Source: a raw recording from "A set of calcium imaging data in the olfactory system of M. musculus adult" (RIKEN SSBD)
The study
Two-photon GCaMP imaging in living adult mice of olfactory sensory neurons, their axon terminals in olfactory bulb glomeruli, and mitral/tufted cells, comparing activity during nasal airflow and during odors at several dilutions.

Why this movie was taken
It is one trial of a concentration series (blank and mixture at 1:100 to 1:8100), not chosen for what it shows. A tracheotomized mouse expresses GCaMP3 (brighter when calcium rises) in mitral/tufted cells; that these are dendrites in glomeruli is inferred. Odor: mixture containing valeraldehyde, 1:900 (inferred from the file label; proportions unknown). Artificial sniffing, about one cycle per 0.6 s (inferred). Odor onset about 55 s is inferred, not recorded; offset is unknown. Both panels show the same 509 x 24 µm strip, about 0.66 µm per displayed pixel. Top: fluorescence, gray, lightly smoothed. Bottom: dF/F against the 48-53 s mean, blurred by 4 µm: black no change, red +30%, yellow +80%, white +150% or more, blue -25%, cyan -50%. 207 frames, 0.106 s apart, each averaging 3 scans, cover 48.0-69.8 s of a 73 s recording. Detector offset, motion and bleaching are uncorrected; a thin single-plane strip cannot separate tissue movement from calcium change with certainty.

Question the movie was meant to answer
Does fluorescence along the strip change around odor delivery or with the sniff cycle, and if so where, when and in which direction?

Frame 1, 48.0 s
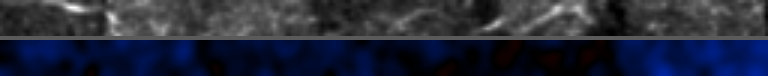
Mitral and tufted cells, the output neurons of the olfactory bulb, are at rest between inputs or nearly so. Each sends an apical dendrite into one glomerulus, where its tuft receives glutamate from sensory axons that share one odorant receptor, while periglomerular and short-axon cells adjust or suppress that drive. Depolarization and spikes let calcium into the tuft, and GCaMP3 brightens, following over some hundreds of milliseconds. In other work, airflow alone can drive some glomeruli, because sensory neurons also respond to mechanical stimulation. With the tracheotomy separating breathing from nasal flow, this trial asks what the diluted odor adds to the sniff-driven rhythm, and whether it excites or inhibits.

GCaMP3 outlines bright, thick processes, probably dendritic shafts, and finely mottled neuropil that is probably glomerular tuft, separated by dark gaps that may be vessels or unlabelled cells. About 7 s before the inferred odor onset, most neuropil sits slightly below its own pre-odor mean, most clearly in the mottled patch past the dark gap beside the branched processes; those processes stay near their mean. That patch may be in the trough of a sniff-locked calcium rhythm, but one frame cannot show a rhythm, and a small tissue shift could also dim it.

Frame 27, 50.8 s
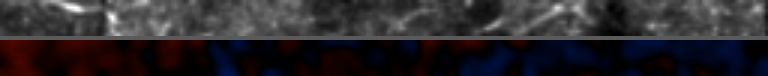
Mitral and tufted tufts along the whole strip rise and fall together about every 0.6 s, with no lasting change, as expected while only airflow reaches the nose. GCaMP3 crests at 48.2, 48.85, 49.4, 50.0 and 50.65 s, swinging roughly 5-10% either side of its mean, and the present view catches the fall after the last crest. Sniff-locked sensory input shared by several glomeruli fits this period; in other work, calcium in sensory terminals and in mitral and tufted cells follows sniffing without odor [PMC7378796]. A trial of this series without odor shows the same rhythm at the same strength.

Each fall takes only 0.2-0.3 s, quick for GCaMP3, so slight movement in depth may contribute, although sideways shifts with each cycle are well under 0.1 µm. The regions are nearly in step. The mottled patch and branched processes reach about 11% below their means at 50.3 s, a deeper trough than the one before, but they climb back within the same cycle.

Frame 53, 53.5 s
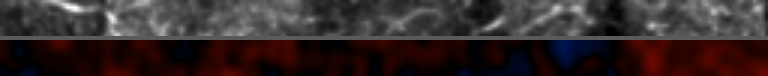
Mitral and tufted tufts keep the same shared sniff rhythm about 1.5 s before the inferred odor onset. GCaMP3 crests near 51.2, 51.8, 52.4, 53.0 and 53.6 s and returns to a trough between each pair, always within about 10-13% of the mean, so every dip belongs to a 0.6 s cycle. The regions follow the rhythm in slightly different order: the dim neuropil that borders the branched processes crests about 0.04 s before the mottled patch. A small spread in when glomeruli receive or pass on airflow drive could produce this, and rigid movement of the whole strip would not.

Beneath the rhythm, the mottled patch drifts from about 2% below to 2% above its mean between 51 and 53 s, while part of the branched processes dims briefly at the end. A trial without odor drifts as much, so neither is a response. The swing in the mottled patch is only slightly larger than elsewhere, which gives little reason to think that airflow drives it much more strongly.

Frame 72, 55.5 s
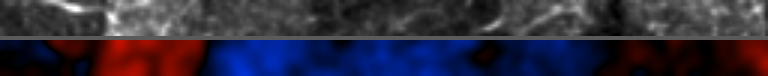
One glomerular territory breaks away from the shared rhythm at about the inferred odor onset, and its neighbours are suppressed at the same moment. Mitral and tufted tufts beside the bright steep shaft rise from 9% below baseline at 55.2 s to about 15% above it at 55.4 s and stay there now. The sharp-edged domain spans about 70 µm, plausible for one glomerulus, and its outlines hold position, so odor-driven glutamate input and calcium entry fit better than movement.

Neighbouring tufts miss the sniff upswing that was due at 55.3 s and sink to 10-14% below baseline, with the branched processes following about 0.1 s later. Suppression therefore starts within about 0.1 s of the excitation. Fast inhibition through periglomerular and short-axon cells could do this; so could odorants that directly silence sensory neurons tuned to airflow.

The mottled patch had crept up to about 7% above its mean by 54.5 s, a rise in its average more than in its sniff swing. Its crest at 55.4 s is unusually small, so it is not yet excited.

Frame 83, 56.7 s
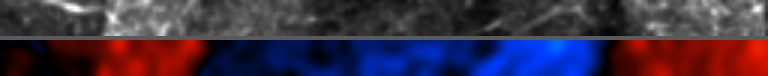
Odor now appears to have split the strip into excited and suppressed glomerular territories. Beside the steep shaft, mitral and tufted tufts pulse from about 5% to 25% above baseline, cresting at 55.9 and 56.6 s. The 0.6 s spacing matches the sniff, so each inhalation probably delivers a new burst of sensory glutamate. The mottled patch, 7% below baseline at 55.7 s, joins with crests of about 17% at 56.0 and 56.6 s. Its crests come about 0.1 s later, perhaps because its receptors bind the odor less strongly.

Between these territories the tufts stay 10-19% below baseline, and the branched processes sink to about 22%. The dim neuropil bordering those processes and the processes themselves also nearly lose their sniff swing, as if their airflow-driven activity were silenced. Rigid movement of the strip would not erase the rhythm there while it grows elsewhere.

Inhibition by local interneurons is one candidate. But in a trial with odor nine times more dilute, almost the same suppression appeared while both excited territories stayed near baseline. Unseen glomeruli may therefore drive the inhibition, or odorants may inhibit the sensory neurons themselves, as sensory imaging in other work allows [PMC7335155].

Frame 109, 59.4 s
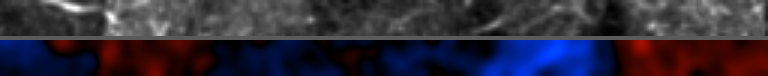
Mitral and tufted tufts stay divided into excited and suppressed territories about 4 s after the inferred odor onset, but the balance is shifting. The territory beside the steep shaft weakens from sniff to sniff, its crests falling from 25% above baseline at 56.6 s to 22% at 57.2 s and 12-14% by 58.3-59.0 s. The mottled patch does the opposite at first, with crests growing to 23-24% at 57.2-57.8 s and still about 20% at 59.0 s. Sensory neuron adaptation or presynaptic inhibition of their terminals could weaken one glomerulus selectively; odor removal alone would less readily spare the other.

Suppression also lifts unevenly. Tufts just beyond the shaft territory touch baseline at their crests from 57.8 s, and those bordering the branched processes step up to near baseline at 59.0-59.3 s, when a weak sniff swing returns to them. The branched processes remain about 17-23% down. This recovery resembles inhibition relaxing with its source, but it also occurred with more dilute odor, when the shaft territory was hardly excited, so fading drive from that neighbour need not be the cause. Outlines stay in place, making drift an unlikely common cause.

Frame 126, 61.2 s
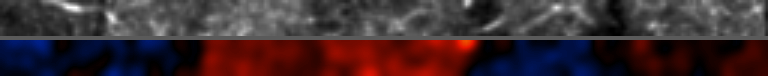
The odor-evoked map begins to reverse about 6 s after the inferred onset. Mitral and tufted tufts between the two excited territories have recovered to baseline and pulse with the sniff, cresting about 7-8% up at 59.7 and 60.3 s. From about 60.8 s they stop returning to their troughs: GCaMP3 climbs to 11-14% above baseline now, up to the edge of the branched processes, at a phase when a trough was due. The branched processes, still 15% down at 61.1 s, recover to only 5% down within the next 0.1 s.

The excited territories keep pulsing until 60.8 s, with crests of about 10% beside the steep shaft and 15% in the mottled patch. Both are now in a sniff trough, slightly below baseline and slightly above it, so their loss is not yet certain.

Odor removal could explain both changes. The bordering tufts and the branched processes turn at about this time in trials at three other dilutions too, as a common end of the odor pulse would produce. The overshoot suggests post-inhibitory rebound or returning airflow input. Stable outlines and the sharp border argue against movement alone.

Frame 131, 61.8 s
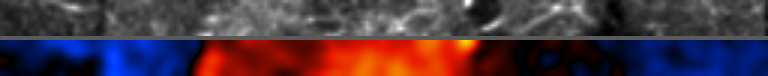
The reversal holds through a whole sniff and deepens, so it is not a single-view swing. Mitral and tufted tufts between the formerly excited territories now form two glomerular domains with different timing. The one nearer the steep shaft crests at about 25% above baseline at 61.4-61.5 s, then falls to 15%, as if following one sniff. The one bordering the branched processes climbs without a trough to about 35% on average, and nearly 50% in places, suggesting building excitation.

Tufts beside the steep shaft sink steadily to 15% below baseline and miss the sniff crest due at 61.4 s, while GCaMP3 rises in neighbours on both sides. Their baseline included airflow-driven activity, so they may have lost that as well as the odor drive. Adapted sensory neurons, after-hyperpolarization or inhibition could each do this. The mottled patch still crests at about 10%, then drops 10% below baseline. The branched processes cross baseline and settle near it, so their suppression has largely lifted.

An off response after odor removal fits best, though the offset time is unknown; in other work some mitral and tufted cells respond to falling odor concentration [PMC6397952].

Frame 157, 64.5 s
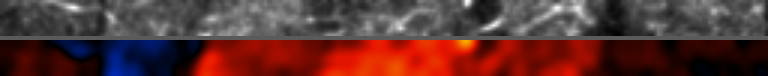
The off-like state peaks, then starts to relax. Mitral and tufted tufts bordering the branched processes reach about 45% above baseline at 62.0 s and again at 63.1 s, with about 60% in places, then decline to crests near 33% by 64.4 s. They now swing clearly with the sniff but never drop below about 24%, so a sniff rhythm rides on sustained excitation. The neighbouring domain crests at 29% at 62.0 s and about 20% at 64.4 s, with troughs falling from 14% to 3%; a narrow edge around its bright processes stays raised. The branched processes overshoot at once, cresting at 16-21% from 62.0 s on, a weaker rebound.

Tufts beside the steep shaft stay near 14% below baseline with their sniff swing almost abolished, then recover to about 8% below on average as the swing returns. The mottled patch climbs from about 8% below to slightly above baseline.

Lateral inhibition from the active domains could cause this suppression, but after more dilute odor the same domain rebounded almost as strongly while the shaft tufts barely sank. After the strongest odor, both formerly excited territories eventually sank further and lost their rhythm. Adaptation of sensory neurons or after-hyperpolarization, scaled to earlier excitation, fits better. Drift cannot produce these opposite trends.

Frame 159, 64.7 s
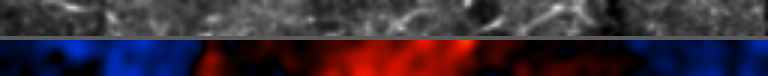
Mitral and tufted tufts along the whole strip drop together into a sniff trough, riding on the slower off-like pattern. GCaMP3 falls by about 6-14 points within 0.2 s. The sniff-following domain goes from 16% above baseline to 2%, except at the narrow edge by its bright processes. The mottled patch and the tufts at the opposite end slip from 3% above baseline to 6-7% below, about their ordinary airflow trough. The suppressed tufts beside the steep shaft sink from 6% to 12% below, the smallest fall, in keeping with their weakened sniff drive.

The domain bordering the branched processes dips from 28% to 18%, so its sustained excitation outlasts the trough. The fall is quick for GCaMP3 decay but similar to the falls before odor, so movement in depth may add to it; it cannot readily explain the differences that remain between territories.

The branched processes lose most of their 16% for the moment. Yet their trough stays slightly above baseline, where before the odor it fell about 8% below, so a mild rebound persists under the rhythm.

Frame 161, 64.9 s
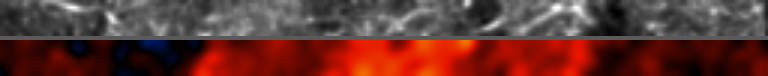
Mitral and tufted tufts along the whole strip rise together out of the trough at 64.7 s, as expected if the next sniff brings fresh sensory glutamate. GCaMP3 gains about 11-16 points in two similar steps over 0.2 s. The sniff-following domain returns to 14% above baseline and the sustained domain to 29%. The mottled patch and the tufts at the opposite end cross to 6-7% above baseline, about their ordinary airflow crest. Tufts beside the steep shaft reach baseline, about 6 points short of their pre-odor crest, so their suppression now looks shallow.

The rise is fast but plausible for GCaMP3; its evenness across oppositely tuned territories still leaves room for cyclic movement in depth. The differences between territories survive both trough and upswing, as a slower calcium pattern beneath the rhythm would.

The branched processes reach 19% and stay 10-12 points above the mottled patch in both phases, consistent with their mild rebound.

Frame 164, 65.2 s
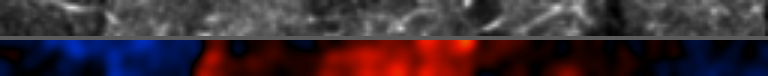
Mitral and tufted tufts finish another sniff cycle and drop into a trough about 0.55 s after the last. Calcium crests around 64.9-65.0 s, then falls in every territory at nearly the same rate. The tufts beside the steep shaft go below baseline first, but only because they start closest to it; measured against their own swing, they do not fall early.

Those tufts crest at about 2% and reach 9% below baseline, close to their pre-odor trough, so their suppression is easing and little of it remains. The sniff-following domain returns to 4% except at its raised edge, whereas the sustained domain keeps 18%, the same as in the previous trough. The branched processes stay at 3% while the mottled patch slips to 2% below. Both troughs are shallower than before odor, which suggests mild excess excitation, more in the branched processes.

The fall is quick for GCaMP3 decay, so movement in depth may contribute.

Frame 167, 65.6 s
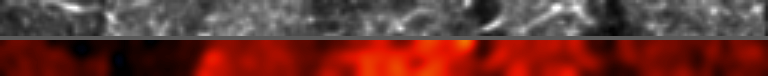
Mitral and tufted tufts take up the next sniff, and the rise does not start everywhere at once. The sustained domain begins brightening by 65.35 s, from 18% to 23%, while the mottled patch and branched processes are still sinking. By 65.5 s GCaMP3 is climbing along the whole strip, and most tufts gain about 11-18 points within 0.2 s. The same domain also ran slightly ahead before odor, by about 0.04 s against the mottled patch, so it probably receives or passes on airflow drive a little earlier, and its present excitation may advance it further. Simple whole-strip movement would not produce this order, though it could enlarge the shared rise.

Compared with 64.9 s, roughly one sniff earlier, the sustained domain reaches a similar 26-27%, while the mottled patch rises higher, to 12%. The branched processes are 20% up, keeping their mild excess. Tufts beside the steep shaft reach 3% and those beyond it 8%. That is near the pre-odor crest beside the shaft, so suppression there is almost gone.

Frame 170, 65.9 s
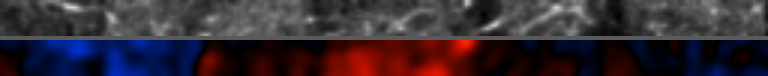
Mitral and tufted tufts leave the sniff crest and fall into another trough, about 0.6 s after the last. The sustained domain starts down first, already past its crest at 65.6 s and at 16% by 65.8 s, while most of the strip holds until 65.7 s and then loses 10-18 points in 0.2 s. Its early fall matches its early rise, as expected if this glomerulus runs slightly ahead within each sniff. Tufts beside the steep shaft fall with the rest. Falls this quick may include some movement in depth.

The sustained domain now troughs at 13%, below the 18% of the last two troughs, so its extra excitation is waning. The sniff-following domain returns to 3% except at its raised edge. Tufts beside and beyond the shaft reach 9% and 6% below baseline, equal to their ordinary airflow troughs, so nothing in this trough shows continuing suppression. The branched processes fall to 1%. Before odor they sank about 8% below baseline at this phase, so a mild excess persists.

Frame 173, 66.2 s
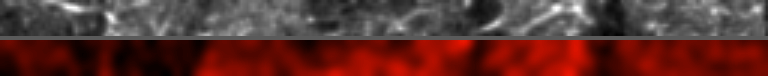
Mitral and tufted tufts take up another sniff about 0.6 s after the last upswing, while the sustained domain shows little sniff response. GCaMP3 there moves only from 13% to 16% above baseline, well short of the 26-27% of the previous crest, while most other tufts gain 8-17 points. Fading off-like drive against a rising sniff input could cancel in this way, and a movement brightening the whole strip equally would not spare one domain.

The branched processes, mottled patch and tufts beside the steep shaft all start rising by 66.0 s; those beyond the shaft follow abruptly at 66.1 s. The sustained domain edges up at 66.0 s too, so it has no clear lead this time.

Tufts beside the shaft crest at 4%, close to their usual pre-odor crest and only slightly below their neighbours, so their sniff response is nearly restored. The branched processes return to 18%, modestly above the mottled patch at 13%.

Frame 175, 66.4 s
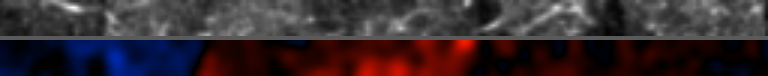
Mitral and tufted tufts slide toward another sniff trough, about 0.5 s after the last. Tufts beside the steep shaft pass below baseline at 66.3 s while most of the strip is still above it, but they started lower, and their fall of 12 points matches the 10-15 points lost elsewhere. At 8% below baseline they are at their ordinary airflow trough. No shortened burst or continuing inhibition is needed there. The branched processes drop from 18% to 3%.

The sustained domain made no larger crest than 16% and eases only to 11%. Its neighbours fall further, so its sniff-locked swing is unusually small in this cycle. Its trough is also lower than the 13% and 18% before it, so the slow excitation is fading as well. GCaMP3 or spiking near a ceiling is unlikely, since this domain was brighter earlier. Uniform movement in depth would not spare it, but could still enlarge the fall elsewhere.

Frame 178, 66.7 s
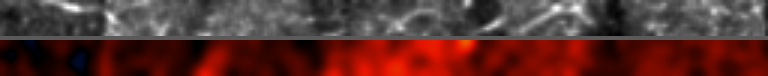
Mitral and tufted tufts enter another sniff upswing, and the sustained domain runs ahead of the rest. At 66.5 s its GCaMP3 climbs from 11% to 20% above baseline, while the branched processes, mottled patch and sniff-following domain slip to baseline or 1-2% below. Those neighbours rise only at 66.6-66.7 s, when the sustained domain has levelled off at 21-22%. It led at 65.4 s as well but not at 66.0 s, so it tends to run early without doing so in every cycle.

Earlier or stronger sensory drive could advance this glomerulus within the sniff, as could rebound firing from its own cells. Uniform movement in depth cannot brighten one domain while dimming its neighbours, though uneven tissue movement might.

Tufts beside the steep shaft rise from 8% below baseline to 6% above it, the same swing as before the odor, so their suppression has lifted.

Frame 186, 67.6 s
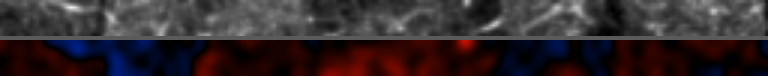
Mitral and tufted tufts pass through another sniff cycle of about 0.6 s, and the sustained domain loses more of its extra excitation. GCaMP3 there stays around 16-17% above baseline through the trough at 67.0-67.2 s and the rise at 67.3 s, then falls to 7%, below its recent troughs of 11-18%. The off-like drive is therefore fading step by step.

The domain also dims from 67.3 to 67.5 s while tufts beyond the steep shaft climb from 5% below baseline to 7% above it. Such opposite changes fit glomeruli driven at different sniff phases better than uniform movement in depth.

Tufts beside the shaft trough at 7% below baseline at 67.0 s, crest at 7% at 67.4 s and are falling again now, an ordinary airflow cycle with no sign of lasting suppression. They crest just before those beyond the shaft, an order already present before odor and in a trial without odor, so it does not show that odor left their excitation cut short. The branched processes are back to 1% below baseline, and their rebound is nearly spent.

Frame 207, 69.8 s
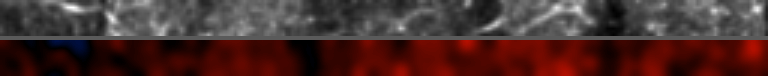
Mitral and tufted tufts in the sustained domain lose the last of their extra excitation, and the strip returns to a shared sniff rhythm. GCaMP3 there crests at 15% at 67.9 s, 17% at 68.5 s, 13% at 69.05 s and 10% now, no higher than in the branched processes and mottled patch. Its troughs fall from 6% at 68.2 s to 3% at 69.5 s. The falling highs and lows continue the decline of the preceding seconds, fitting an off-like drive that wanes gradually.

All other territories swing about 5-10% either side of a level near their pre-odor mean every 0.6 s. Tufts beside the steep shaft dip to 7-11% below baseline in troughs and reach about 5% above it in crests, the ordinary airflow swing they had before odor. The rhythm therefore outlasts the odor-evoked map, as expected if airflow keeps driving these glomeruli.

A bright process at the sustained domain's edge stays somewhat raised throughout, perhaps from slower calcium clearance or slight displacement.

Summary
Mitral and tufted cells receive glutamate from sensory axons through tufts in glomeruli, while local interneurons can suppress them. GCaMP3 reports the resulting calcium. From 48 to 55 s, all tufts swung together by about 5-10% every 0.6 s, as in a trial without odor, so airflow alone probably drives this rhythm.

At about 55.4 s, near the inferred odor onset, tufts beside the steep shaft rose and soon crested at 25% above baseline; the mottled patch followed, reaching 24% at 57.8 s. Both kept pulsing with the sniff. At the same moment intervening tufts sank 10-19% and the branched processes about 22%; the processes and the dim tufts beside them nearly lost their rhythm. The shaft territory weakened from 57 s, while the mottled patch held until about 59 s.

Around 61 s the map reversed. The domain bordering the branched processes climbed to about 45% at 62-63 s, its neighbour to 29%, and the branched processes overshot mildly. Tufts beside the shaft sank to about 15% below baseline with almost no sniff swing, then recovered by about 65-66 s. The sustained domain declined gradually from 63 s. By 69.8 s the territories were nearly alike and the shared rhythm continued. This resembles an off response, although odor offset is unknown.

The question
Yes for both, with limits on cause. Near the inferred odor onset, fluorescence rises beside the steep shaft and in the mottled patch and falls in the branched processes and intervening tufts (from 55.3-55.4 s). It reverses from about 61 s and largely evens out by 69.8 s. The trial without odor shows no such split or reversal, only slow drift, largest in the branched processes late on. Suppression and rebound recur at nearly the same times at 1:100, 1:2700 and 1:8100, whereas clear excitation beside the shaft and in the mottled patch recurs only at 1:100. Odor is therefore the likely cause, although each dilution was examined once and no stimulus or airflow record exists.

A cycle of about 0.60 s is present throughout and equally strong without odor, so it follows the sniff, not the odor. Movement in depth may add to it. It cannot be the whole source, because the rhythm nearly vanishes in some territories while it grows in others.

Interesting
1. The rebound after about 61 s hardly depends on concentration: the sustained domain reached sniff-averaged levels of about 33-40% at all four dilutions, even when the shaft and mottled territories had not been excited. Post-inhibitory rebound or returning airflow input could cause it. I am confident of the reversal, not of its mechanism. Recording valve timing, varying odor duration and imaging sensory terminals as well would separate inherited from bulbar effects.

2. Suppression during odor and after it may have different sources. During odor, the branched processes sank about as far with odor nine times weaker, so the visible excited territories need not be its source. Afterwards, tufts beside the steep shaft sank and lost their sniff swing for about 2 s. This was slower to appear but deeper and lasting at 1:100, and absent or slight after dilute odor, as adaptation or after-hyperpolarization would predict. Confidence is moderate for the pattern and low for the mechanism. Terminal imaging and local GABA receptor block could test it.

3. Glomeruli keep or lose the airflow rhythm separately. The sustained domain's swing fell from about 5% to 1% during odor while the mottled patch's grew to 10%, and after the 1:100 odor the mottled patch stopped pulsing altogether while neighbours continued. The sustained domain also crested about 0.04 s before the mottled patch without odor, and often earlier still during its rebound (65.4, 66.5 s). I am fairly sure of the gating and less sure of the lead. Faster imaging with recorded airflow and a calcium-insensitive marker would separate calcium from movement.

